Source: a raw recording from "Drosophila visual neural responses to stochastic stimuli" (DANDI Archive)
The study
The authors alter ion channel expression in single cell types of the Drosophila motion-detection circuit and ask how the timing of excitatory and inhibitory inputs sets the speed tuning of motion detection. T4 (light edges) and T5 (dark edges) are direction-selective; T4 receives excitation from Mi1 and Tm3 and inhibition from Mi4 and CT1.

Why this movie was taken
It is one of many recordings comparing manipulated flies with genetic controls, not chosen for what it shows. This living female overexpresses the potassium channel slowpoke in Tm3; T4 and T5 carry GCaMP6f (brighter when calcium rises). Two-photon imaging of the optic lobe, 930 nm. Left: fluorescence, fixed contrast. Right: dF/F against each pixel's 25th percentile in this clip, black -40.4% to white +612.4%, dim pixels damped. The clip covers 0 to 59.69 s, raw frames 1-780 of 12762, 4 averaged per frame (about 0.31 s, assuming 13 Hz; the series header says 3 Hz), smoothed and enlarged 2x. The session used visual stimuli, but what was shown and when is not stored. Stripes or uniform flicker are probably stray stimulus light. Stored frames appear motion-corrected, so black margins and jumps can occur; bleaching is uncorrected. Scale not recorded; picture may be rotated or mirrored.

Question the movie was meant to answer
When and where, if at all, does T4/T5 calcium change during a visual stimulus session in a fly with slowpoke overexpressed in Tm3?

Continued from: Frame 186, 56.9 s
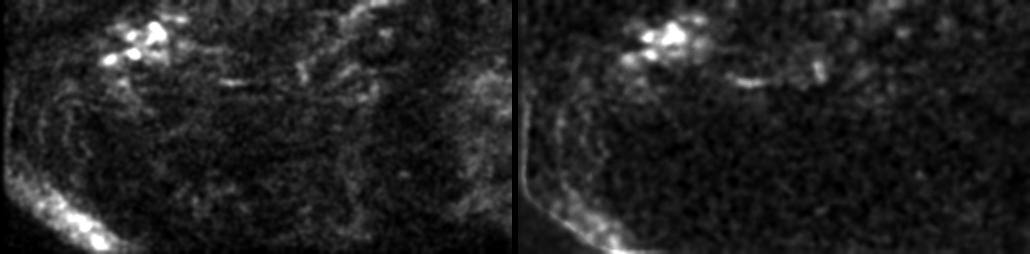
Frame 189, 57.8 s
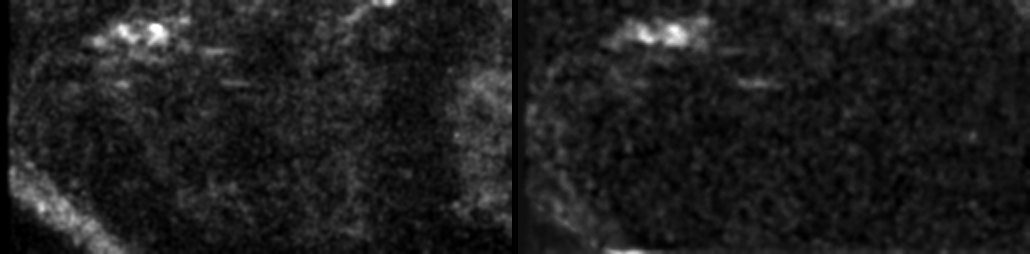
The tufted T4/T5 arbor completes its third response in the familiar order, but its farthest boutons hold their calcium longer than before. The boutons just behind them dim by 57.2 s, linger weakly at 57.5 s and are nearly lost by 57.8 s. The farthest ones stay near the top of the dF/F range through 57.5 s and are still clearly raised at 57.8 s. About 1.5 s after onset they keep some 90% of their peak rise, where in the two earlier events they had fallen to about 60%. Longer or stronger drive to these terminals, plus slow GCaMP6f decay, would explain this.

The short process deeper than the tuft is nearly gone by 57.2 s while the thin neurite beside it fades gradually, so their drive probably differs. The deep bouton cluster that dominated at 32.9-33.2 s shows no comparable rise; only a weakly raised strand appears near the field edge. The same cells therefore respond with variable strength, even if the stimulus recurs.

An outer curved neurite stands out at 57.5 s, and the outer fibres stay raised at 57.8 s. The end of the band that rose first is falling by then while its outer end holds, so drive is again moving outward along the band, as at 9.2 s.

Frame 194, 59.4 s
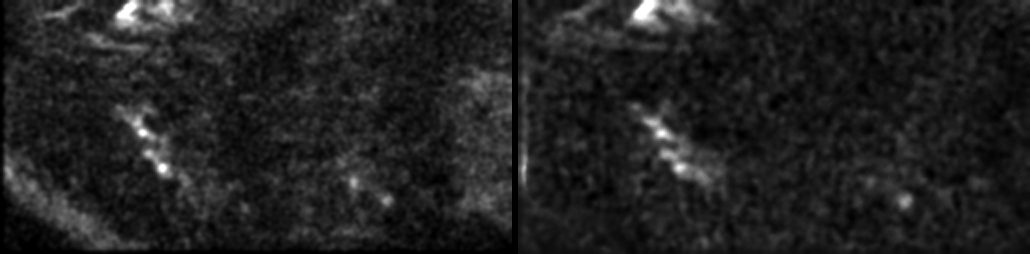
Calcium drive in T4/T5 passes from the tuft to other processes, much as after its two earlier activations. The tuft's farthest boutons weaken at 58.2 s as the outer curved neurites reach their strongest level. By 58.5 s the arbor at the field edge is raised, and it reaches the top of the dF/F range by 58.8-59.4 s, again about two to three seconds after tuft onset. The band and opposite mass stay in place, so the shift is unlikely to be movement alone. Neurites beside the arbor also brighten, probably its axons.

A beaded strand deeper than the edge arbor starts at 59.1 s at its end nearer the corner band and rises along its length by 59.4 s, while two boutons near the opposite mass join in. The strand lies where the cluster was active at 11.1-11.7 s, about 48 s or two cycles earlier, and there too the end nearer the band led. No comparable response was seen in this strand in the second cycle, so it is recruited unevenly. Background in the unlabelled corner, probably stray stimulus light, is rising again.

A recurring light edge reaching different receptive fields in turn remains the likeliest cause. The border line is probably partly a motion-correction effect. None of this timing can be assigned to slowpoke in Tm3 from this clip.

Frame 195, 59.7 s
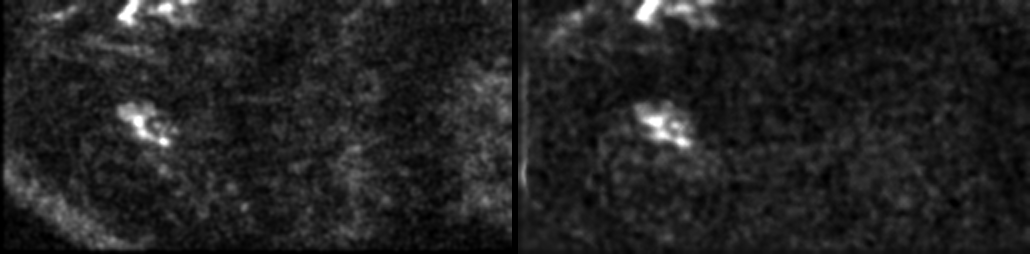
Calcium moves along the beaded T4/T5 strand and becomes concentrated in the half nearer the edge arbor. Boutons already active there at 59.4 s stay in place and brighten to near the top of the dF/F range, neighbouring swellings join beside them, and raw fluorescence rises at the same sites, so these terminals are probably still gaining calcium. The strand's other end, nearer the corner band, loses about 60% of its rise within 0.3 s. The same half-to-half passage, with a similar fall, took place at 11.4-11.7 s, and no in-plane shift accompanies it now. An edge leaving one group of receptive fields and driving the next is therefore the best explanation, though such a loss is fast for GCaMP6f and a small focal change could add to it. The boutons near the opposite mass fade in the same step.

The edge arbor stays near the top of the dF/F range, about a second into its response, consistent with sustained drive. The clip ends before either site decays, so it cannot show how long these responses last.

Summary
T4 and T5 compare signals from neighbouring points in space and report edge direction to the lobula plate. Here their processes mostly rest near baseline and respond in sparse groups, in step with a slow light cycle. Background in the unlabelled corner, probably stray stimulus light, rises from about 7.5, 32 and 56 s, holds a plateau (about 13-20 and 38-45 s), and falls to dark by about 25 and 50 s. Strong responses come during the changes; plateaus and dark spells are nearly quiet.

During each brightening, calcium rises in one end of the corner band, the inner curved neurites and the near tuft (first clear at 7.7, 32.0 and 56.0 s). It then moves along the band, to outer neurites, farther tuft boutons and, two to three seconds after onset, the edge arbor (9.8-12.6, 34.2-36.6 and 58.5-59.7 s). These are probably T4 dendrites, axons and terminals. A deep row responds at 12.0-12.3 and 34.2-34.5 s, and a beaded strand at 11.1-12.0 and 59.1-59.7 s. During dimming, other terminals respond: a looped group at 23.1-23.4 s, then the strand, and a deep terminal weakly at 24.0 s and strongly at 46.5-47.1 s. Parts of the opposite mass rise locally near 12-15 and 34 s.

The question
The movie answers this largely. T4/T5 calcium clearly changes, in the band, curved neurites, tuft, edge arbor and several deeper groups, mainly while the display brightens or dims. The frames at 32.3 s (tuft pathway), 12.0 and 59.7 s (edge arbor) and 23.1 s (dimming) show this best, with 18.5 and 30.5 s for contrast.

Repeats about 24 s apart, tied to the light cycle, make visual drive very likely, though the stimulus itself is not stored. Clips from four other flies, two of them genetic controls, show a similar light cycle and their strongest responses near its changes. This supports a shared stimulus, not a slowpoke effect: different planes in single flies cannot show one. T4 and T5 carry the same label and are separated only by inference. Focal shifts may alter some changes.

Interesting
1. Brightening and dimming recruit mostly different processes, and the band is strong only in brightening. This could separate T4 from T5, in which the band is T4 dendrites. Confidence is moderate, since the band and tuft also rise weakly at 47.1-47.7 s. Light and dark edges shown separately, with T4-only and T5-only drivers, would test it.

2. Activity travels along the band, from inner to outer neurites and from tuft to edge arbor, in all three cycles. This could be one edge moving across matched dendrites and terminals. I am confident of the order and fairly confident of its cause. Aligning the full recording to stimulus logs and reversing edge direction would test it; the interval depends on the assumed 13 Hz.

3. Response strength and timing vary between cycles: the deep cluster is strong only in the second, the beaded strand responds in the first and third, and the row comes earlier relative to the edge arbor in the second. Behavioural state, different stimuli or focal drift could explain this. Confidence that it is biological is low. Repeated identical trials with a calcium-insensitive reference label and behavioural tracking, in manipulated and control flies, would help.

